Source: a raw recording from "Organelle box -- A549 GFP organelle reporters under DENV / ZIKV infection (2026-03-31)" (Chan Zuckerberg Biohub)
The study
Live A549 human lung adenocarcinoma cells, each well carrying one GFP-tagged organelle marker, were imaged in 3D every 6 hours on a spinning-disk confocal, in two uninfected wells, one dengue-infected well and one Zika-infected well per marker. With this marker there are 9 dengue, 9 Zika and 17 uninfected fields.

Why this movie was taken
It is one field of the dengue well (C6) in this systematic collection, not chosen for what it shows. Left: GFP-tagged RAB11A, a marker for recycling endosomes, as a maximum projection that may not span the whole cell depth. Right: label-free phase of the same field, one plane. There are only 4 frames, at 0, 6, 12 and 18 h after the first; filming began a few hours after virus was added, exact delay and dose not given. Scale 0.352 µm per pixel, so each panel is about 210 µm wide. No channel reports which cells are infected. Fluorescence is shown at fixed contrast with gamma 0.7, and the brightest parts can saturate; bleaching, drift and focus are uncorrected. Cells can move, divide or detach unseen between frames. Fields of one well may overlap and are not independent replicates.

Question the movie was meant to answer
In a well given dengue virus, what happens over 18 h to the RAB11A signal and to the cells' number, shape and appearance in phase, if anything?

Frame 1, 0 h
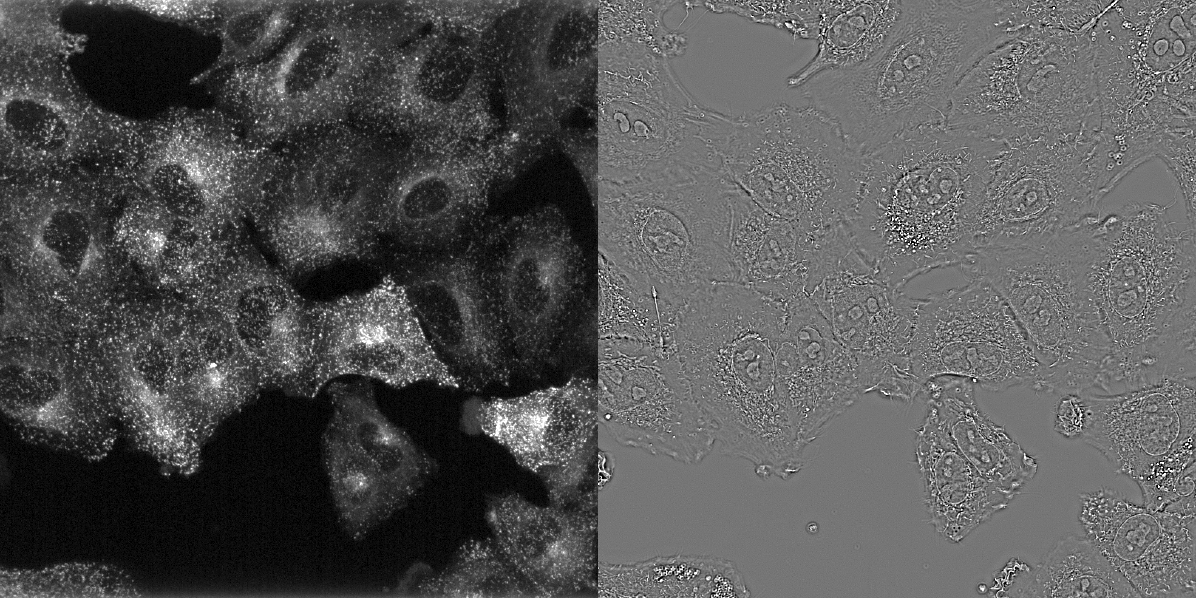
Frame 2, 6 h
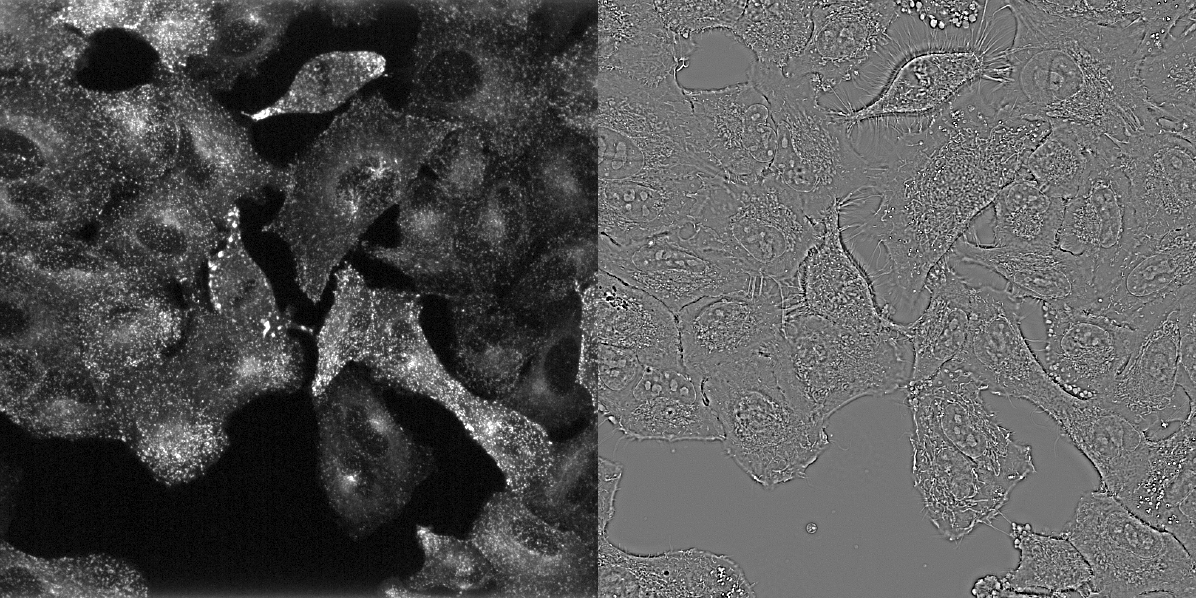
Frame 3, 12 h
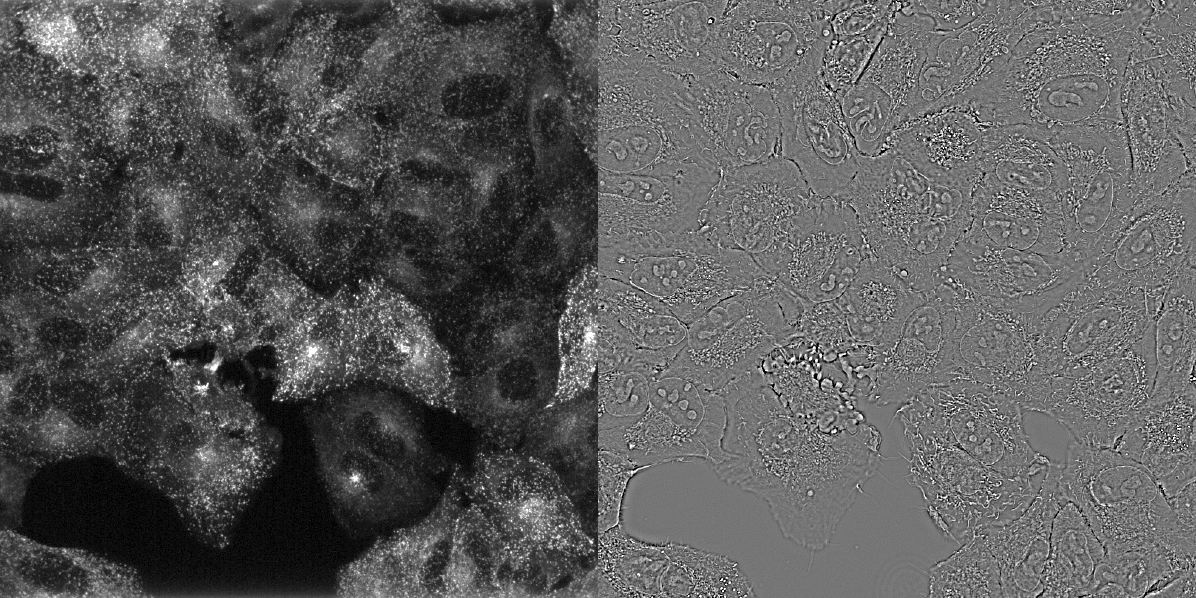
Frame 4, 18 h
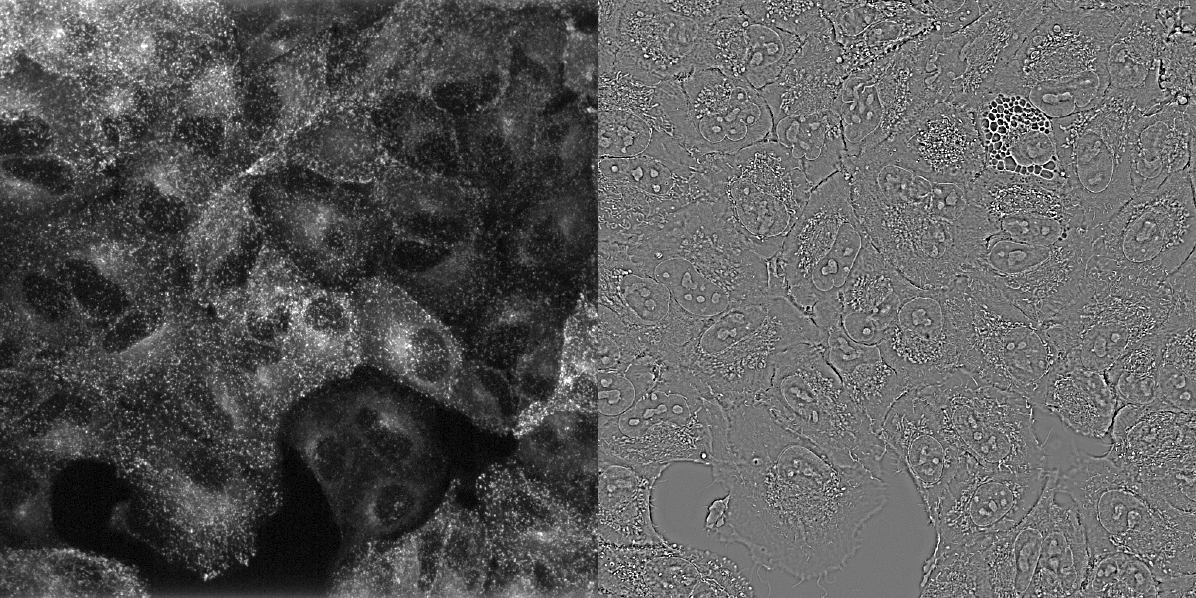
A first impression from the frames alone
One cell fills with foam-like perinuclear vacuoles within 6 h, without clear RAB11A outlines. Seen: at 18 h tightly packed round vacuoles, mostly 1 to 2.5 µm, surround one nucleus. No cell there had them at 12 h, and neighbours at similar density are not foamy. The RAB11A panel shows no clear rings around them. Known: in other work Zika induces massive ER-derived vacuoles; PIKfyve failure, macropinocytosis and ER stress also produce foam. Inference: the missing RAB11A rings make swollen recycling endosomes less likely and leave endolysosomes, macropinosomes or dilated ER. The restriction to one cell could mean a single heavily infected cell or sporadic stress.

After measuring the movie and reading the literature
One cell turns foamy in a dengue-treated well
In one of six movies examined, a single lung cell in a well given dengue virus filled with about a hundred clear bubbles around its nucleus between two pictures six hours apart, without a clear outline of the recycling-endosome marker; what the bubbles are, and whether the virus caused them, was not tested.

The tests that would name these vacuoles or blame dengue cannot be run here: there is no lysosome, ER, fluid-uptake or viral stain, no z-stack and no blind count of all 35 fields. What follows rests on one cell, in one of six movies (1 of 3 dengue, 0 of 1 Zika, 0 of 2 uninfected).

At 18 h that cell's cytoplasm is a honeycomb of clear compartments around an intact nucleus. Ninety-nine vacuoles were segmented, with dark cores of median 1.5 µm and maximum 2.7 µm. None were there at 12 h; the likely predecessor, matched by eye, had an ordinary granular patch. Neighbours in the frame are sharp, so defocus is unlikely. The phase image is a single plane, so its projection cannot have made the foam, although other planes were not seen. Lumens are dark, whereas droplets here are bright; fluid is the better inference.

The RAB11A result is weaker. Signal is 21% lower over lumens than walls, more than in 3,000 shifted placements, but some contrast (1.5-2.8 of 6.2) survives small shifts, so part is a regional gradient. The profile around 28 larger vacuoles rises from centre to wall and then stays flat, with error bars that permit a faint ring; the correlation with walls is 0.17. The pattern suits marker in cytoplasm between vacuoles. Maximum projection and reduced resolution could blur true rings or add signal from above and below, so their absence is not proven. Strong rings can be seen in this format: RAB11A outlines membranes in one Zika cell. The brighter juxtanuclear patch, suggesting a spared recycling compartment, was chosen by hand.

A closed-rim detector scored 13 in the foam and at most 4 in the other 23 frames. It was designed on this case and misses large vacuoles; a cruder measure separated less well (312 versus up to 260). Two Zika cells have larger, irregular clear spaces of another form.

I favour endolysosomes or macropinosomes (about 45%) over dilated ER (about 35%), as inference only. Dengue as a contributor is about 30%: the field was selected for the cell, and none was found in two other dengue fields. Vacuolation is known with Zika, where it is ER-derived, in dengue-exposed blood phagocytes and in drug-treated A549. The nearest paper opened is PMC7508361. What remains new is one descriptive A549 example with RAB11A alongside. The record says nothing on it, and no paper on the collection was found. A blind count with the ER-marker (SEC61B) and early-endosome-marker (EEA1) wells is the next test.

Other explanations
1) Dilated ER (paraptosis-like, as reported for Zika), about 35%. For: late frame, infected well, no resolved RAB11A rings. Against: form differs from the large irregular spaces in the one Zika field opened. No ER marker here, so untested. 2) Swollen RAB11A recycling endosomes, about 10%. For: walls brighter than lumens, correlation 0.17. Against: no resolved radial peak; RAB11A does outline membranes around clear spaces in one Zika-field cell, so strong rings can be seen in this format. Thin rings may be lost in projection. 3) Lipid droplets or inverted contrast, about 5%. Against: droplets are bright in focus and neighbours in this frame are sharp. 4) Mitochondria or other, about 5%. On cause: sporadic stress or death in a GFP-expressing, repeatedly imaged culture is at least as likely as virus; groups of 2-4 dark vacuoles occur in uninfected fields too.

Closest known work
Nearest opened: PMC7508361 (passages): Zika in human myoblasts, strong vacuolization with ER changes at 48 h, called paraptosis-like; flavivirus and vacuoles the same, virus, cell type and time different. It cites Monel 2017, PMC5470047 (tried, not open), massive vacuolization in Zika-infected cells. PMC6971992 (review, passages opened) states those vacuoles are ER-derived. PMC8121593 (passages): dengue in whole blood, 82.5% versus 24.1% (mock) vacuolated cells at 24 h, linked to TNF-alpha; same virus, blood phagocytes. PMC9267113 (passages): drug-induced macropinosome vacuoles in A549 at 4 h; same cell line, no virus. PMC10803372 (abstract opening only): PIKfyve inhibition vacuolates cells. LEFT AS NEW: only one A549 cell in a dengue-treated well with RAB11A imaged alongside; no mechanism or frequency.

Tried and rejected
The dark-blob count was not specific (312 in the foam, but 260 in a Zika and 225 in an uninfected frame at rounded or dying cells) and was replaced by the closed-rim detector, itself designed after seeing the case. The zero-shift wall-GFP correlation (0.17) first hinted at RAB11A on walls; the radial profile showed no resolved peak. Treating the whole 21% wall-lumen difference as local was rejected, since shifted masks keep +1.5 to +2.8 of 6.2. Bubbly cells in other fields were rejected as repeats: bright blebbing or disintegrating cells or bright droplets. A claim of dengue specificity was rejected: 1 of 3 versus 0 of 2 fields.

